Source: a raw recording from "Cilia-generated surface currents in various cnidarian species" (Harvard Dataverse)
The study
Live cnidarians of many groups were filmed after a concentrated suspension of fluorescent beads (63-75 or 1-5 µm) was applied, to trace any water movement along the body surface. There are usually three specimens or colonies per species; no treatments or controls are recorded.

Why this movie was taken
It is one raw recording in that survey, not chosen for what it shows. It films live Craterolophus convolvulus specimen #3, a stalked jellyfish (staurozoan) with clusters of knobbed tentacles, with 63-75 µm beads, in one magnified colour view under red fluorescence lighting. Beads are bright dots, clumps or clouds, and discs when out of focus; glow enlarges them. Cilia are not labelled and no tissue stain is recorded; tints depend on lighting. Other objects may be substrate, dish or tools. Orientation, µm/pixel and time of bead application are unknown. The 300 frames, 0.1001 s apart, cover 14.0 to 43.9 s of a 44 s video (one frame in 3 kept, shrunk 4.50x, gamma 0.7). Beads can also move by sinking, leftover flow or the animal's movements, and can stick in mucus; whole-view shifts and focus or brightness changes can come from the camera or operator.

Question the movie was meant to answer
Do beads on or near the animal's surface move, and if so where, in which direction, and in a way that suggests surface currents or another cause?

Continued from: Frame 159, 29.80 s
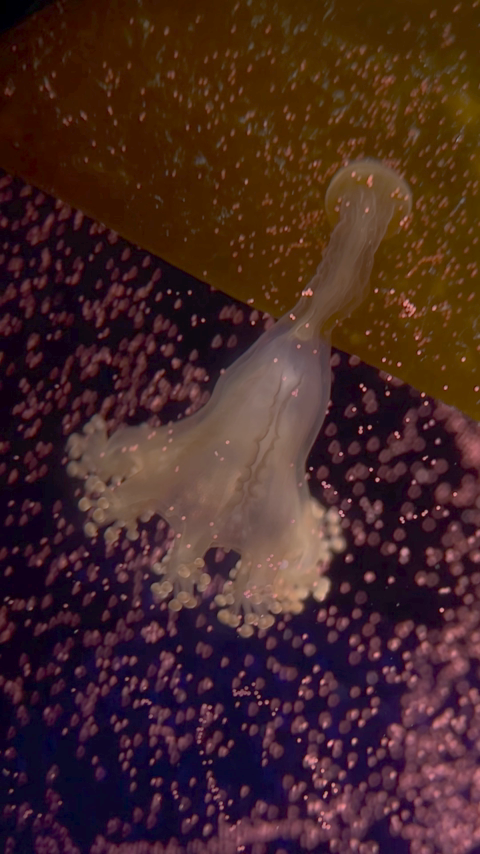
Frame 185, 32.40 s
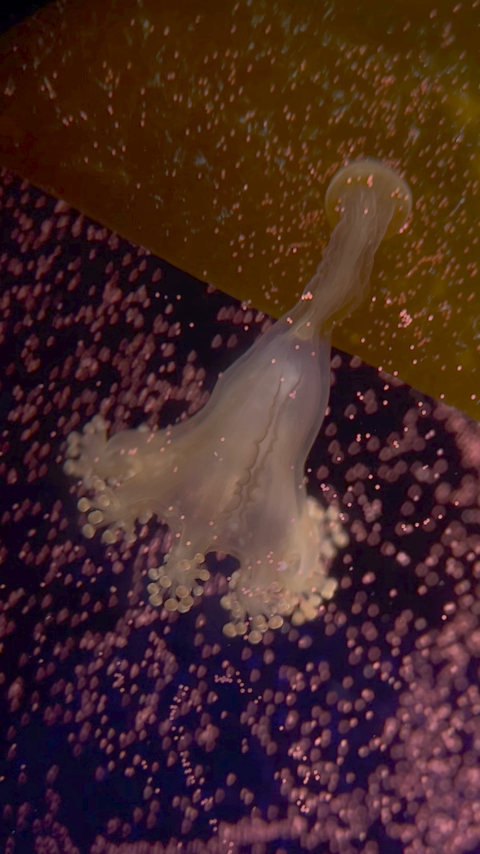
The animal continues to re-extend its arms, now slowly. The two lower arms and the cluster nearest the dense bead mass creep outward, and their rounded knobs separate further, so more of the thin tentacle stalks shows. The pedal disc, stalk and neck barely change, which keeps the movement local to the rim. This slow tail fits fading muscle contraction, with elastic mesoglea and internal fluid pressure drawing out the last of the tissue, and it restores an open, prey-catching posture.

The sharp bead clumps below the arms drift stalkward and away from the bead mass, still slowing and largely keeping their arrangement, as rafts in dying flow would. A small bead group over the lower arm's cluster behaves differently: it stays almost in place while the knobs creep outward beneath or beside it. It could be lightly held by mucus or tentacles, or lie in slower water close to the animal; capture is not shown. No bead stream along the calyx or arms points to ciliary transport.

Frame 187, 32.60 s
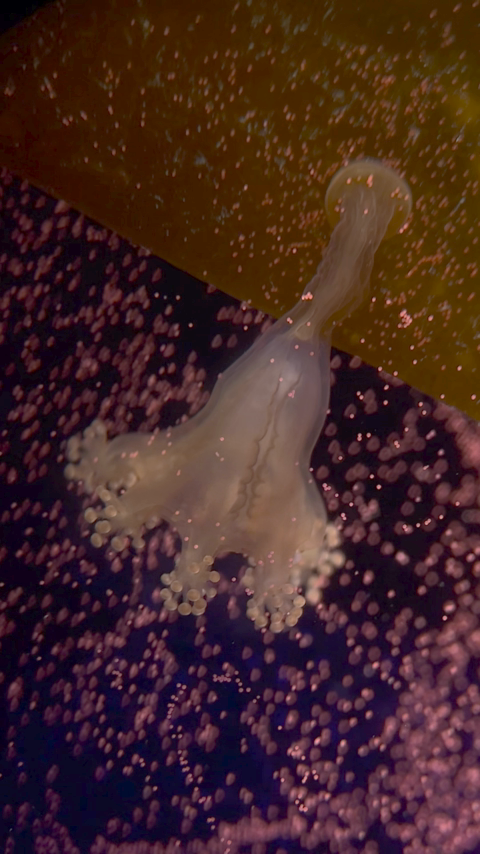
The animal makes a fast, probably muscular twitch on the side of the calyx facing the dense bead mass, cutting short its slow re-extension. By 32.50 s the arm there has abruptly pulled its cluster toward the stalk and off the neighbouring lower arm, which it had overlapped. The calyx wall beside it then bulges outward, while the other visible arms swing toward that side, pivoting around a neck that hardly moves. The pattern closely repeats the twitch near 16 s, including where and roughly how far each arm moves. The pedal disc and stalk barely change. Beads right beside the moving wall are displaced a little, but those farther out do not jump, arguing against a camera shift or a broad push of water. Uneven contraction of coronal or longitudinal muscles probably tilts the rim; its trigger is not visible, and spontaneous, irregular muscle activity is known in the staurozoan Haliclystus [PMC5088631].

Sharp beads over the calyx stay almost fixed as tissue slides beneath them. The group over the lower arm's cluster is also left behind as its knobs move, so my suggestion that mucus or tentacles held it is now unlikely. These beads probably float above the animal and cannot report ciliary flow at its surface.

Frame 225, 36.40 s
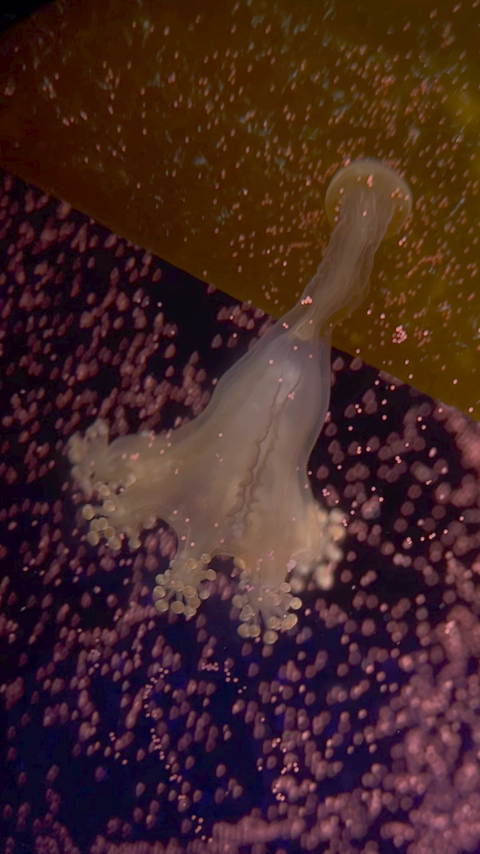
The animal recovers from the twitch and slowly re-extends its arms, with no second contraction visible. Both lower arms sway further toward the dense bead mass until about 33.2 s, come roughly halfway back by about 34 s, then creep outward and away from it ever more slowly, so one is still slightly short of its earlier place at 36.4 s. The bulge in the calyx wall flattens, a gap reopens beside the cluster nearest the bead mass, and thin tentacle stalks show again between the lower arm's knobs. The pedal disc, stalk and neck hold still. Such a slowing return fits muscle relaxation, with elastic mesoglea and fluid pressure restoring the open feeding posture.

Sharp rafts beyond the arms still creep stalkward, but a clump beside the neck drifts the opposite way, toward calyx level, about as fast as they do. The floating layer therefore does not move as one sheet; a weak eddy is one possible cause. A faint draw toward the animal cannot be excluded, but no beads follow a path along its surface.

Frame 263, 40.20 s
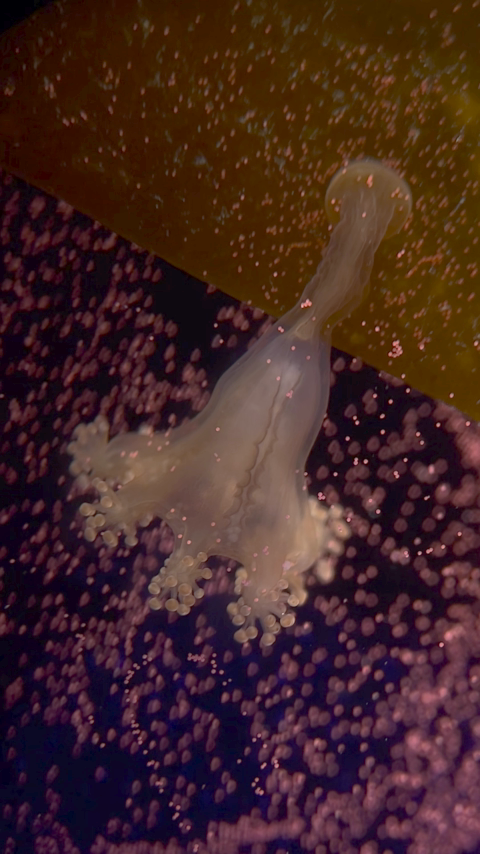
The animal keeps reopening its rim, now at a slow creep, with no further twitch. The two lower arms ease away from the dense bead mass; the one nearer that mass fans out its knobs slightly, and the cluster beside the calyx opens a little more. The pedal disc, stalk and neck hold still. With no reversal or new contraction, this fits residual muscle tone fading while elastic mesoglea and internal fluid pressure hold the arms ready to catch prey.

Sharp rafts beyond the arms still drift stalkward and away from the bead mass, but the one nearest the arms moves less than those farther out, and beads over the lower arm barely move. The clump beside the neck continues the opposite way, toward calyx level, along with other sharp beads well out from the animal on that side. That drift has slowed little since about 30 s, while the rafts have slowed to under half their speed, so one dying eddy does not explain both; a separate weak circulation in the dish is possible. A ciliary current would be expected to move beads fastest close to the tissue; these slow toward it. If they float well above the animal, however, weak ciliary flow at its surface remains untested.

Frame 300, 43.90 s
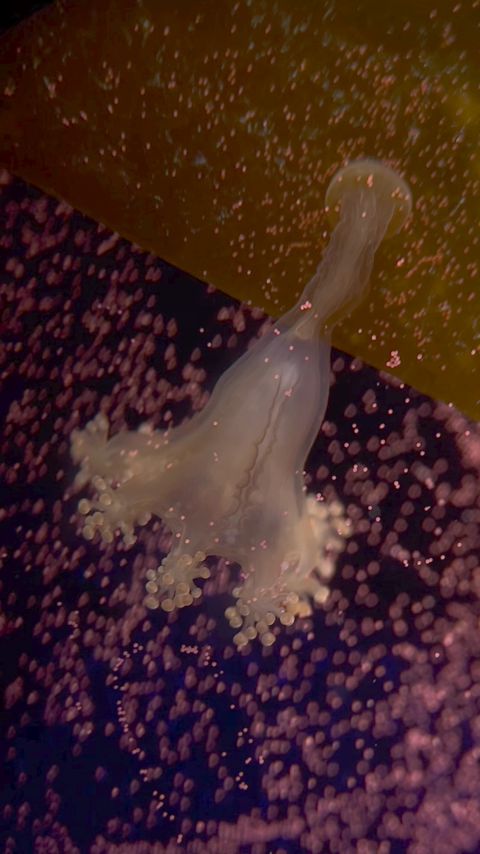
The animal keeps re-extending its rim, with no new twitch. Both lower arms creep farther from the dense bead mass, while a tentacle partly hidden behind the nearer arm eases out toward it. From about 42.7 s a blurred, yellowish body emerges between them, probably deeper tentacle knobs uncovered as the clusters part; held material cannot be excluded, but no capture is seen. The pedal disc, stalk and neck stay put, so this still fits fading muscle tone and passive re-expansion at the rim.

Floating rafts beyond the arms drift stalkward and away from the bead mass, the outer ones faster, while the clump beside the neck moves the opposite way. Both now move at roughly 1% of the neck-to-tip length per second, about the speed of the stalkward drift seen in open water before the tool entered, so a weak background circulation may contribute besides flow left by the stirring. Beads over the calyx barely move and form no directed stream, so the movie ends without clear evidence of ciliary transport. Since many probably float above the tissue, weak surface currents remain possible.

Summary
A stalked jellyfish grips its substrate with a pedal disc, while a flexible neck lets its calyx yield to moving water. Muscles of the calyx and arms move the rim locally, and elastic mesoglea probably helps restore posture. At 14.0 s the animal was open and relaxed. At 15.9 to 16.4 s it twitched, swinging its rim to one side while the water around it stayed still, and largely relaxed by 17.8 s. From 18.0 to 19.1 s the tool and its wake threw the calyx back and forth, yet the disc held and no clear withdrawal appeared. The calyx then swung passively and, by 22.2 s, settled close to its starting lean. Several arms probably contracted, mainly from 22.8 to 24.1 s, as the calyx leaned and swung back, then reopened from about 26.6 s. A second twitch, very like the first, interrupted this by 32.5 s. Slow re-extension followed to 43.9 s, probably as muscle tone faded, returning the tentacle clusters to a prey-catching posture.

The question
The movie answers this partly. Beads near the animal clearly move, but their motion points to causes other than cilia. The best view of the surface is before the tool: many beads rode with the wall during the first twitch, so they touched it, and from 14.0 to 15.7 s those on the middle of the calyx did not measurably shift along it. That argues against a brisk current there, though mucus could have held them. From 18.0 to 19.3 s tool-driven flow streaks and redistributes beads. Later, sharp rafts beyond the arms drift stalkward and away from the former bead mass, slowing from about 6% to 1% of the neck-to-tip length per second between 26 and 44 s. Beads beside the neck drift the opposite way, slowing much less, so leftover stirring and a weak background circulation may both contribute. Beads over the calyx barely move at the end, and tissue slides beneath some at 19.3 to 19.6 s and 32.5 s, so many probably float above it. Weak ciliary currents therefore remain untested, not excluded.

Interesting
1. Several arms drew in only after the tool left, then reopened. Another specimen of this species, open before a similar tool entered, was drawn in as it left and reopened over about 20 s, which favours a response to the disturbance. Spontaneous activity also occurs in the staurozoan Haliclystus [PMC5088631]. I am fairly confident of contraction, less so of its trigger. Repeated water pulses, sham trials and undisturbed recordings would separate these, and a muscle relaxant should abolish contraction.

2. Two one-sided twitches, near 16 and 32.5 s, moved the arms in nearly the same pattern, the first before the tool appeared. Neither had a visible trigger, so they may be spontaneous. The coronal muscle of this species is divided into eight sections between the arms [PMC5088631], so one sector may contract alone. I am moderately confident; twisting could exaggerate it. Side-view, high-speed filming with touch or electrical stimulation of single arms could test this.

3. Far fewer beads overlie the calyx at 19.3 s than at 14.0 s, and few return. They rode with the wall through the gentle first twitch but some came off at its edge in the faster swing at 18.1 s, so the surface may hold particles weakly and shear may clean it easily. I have low to moderate confidence. Side-view focus stacks, mucus staining and calibrated flow, with and without blocked cilia, could test it.

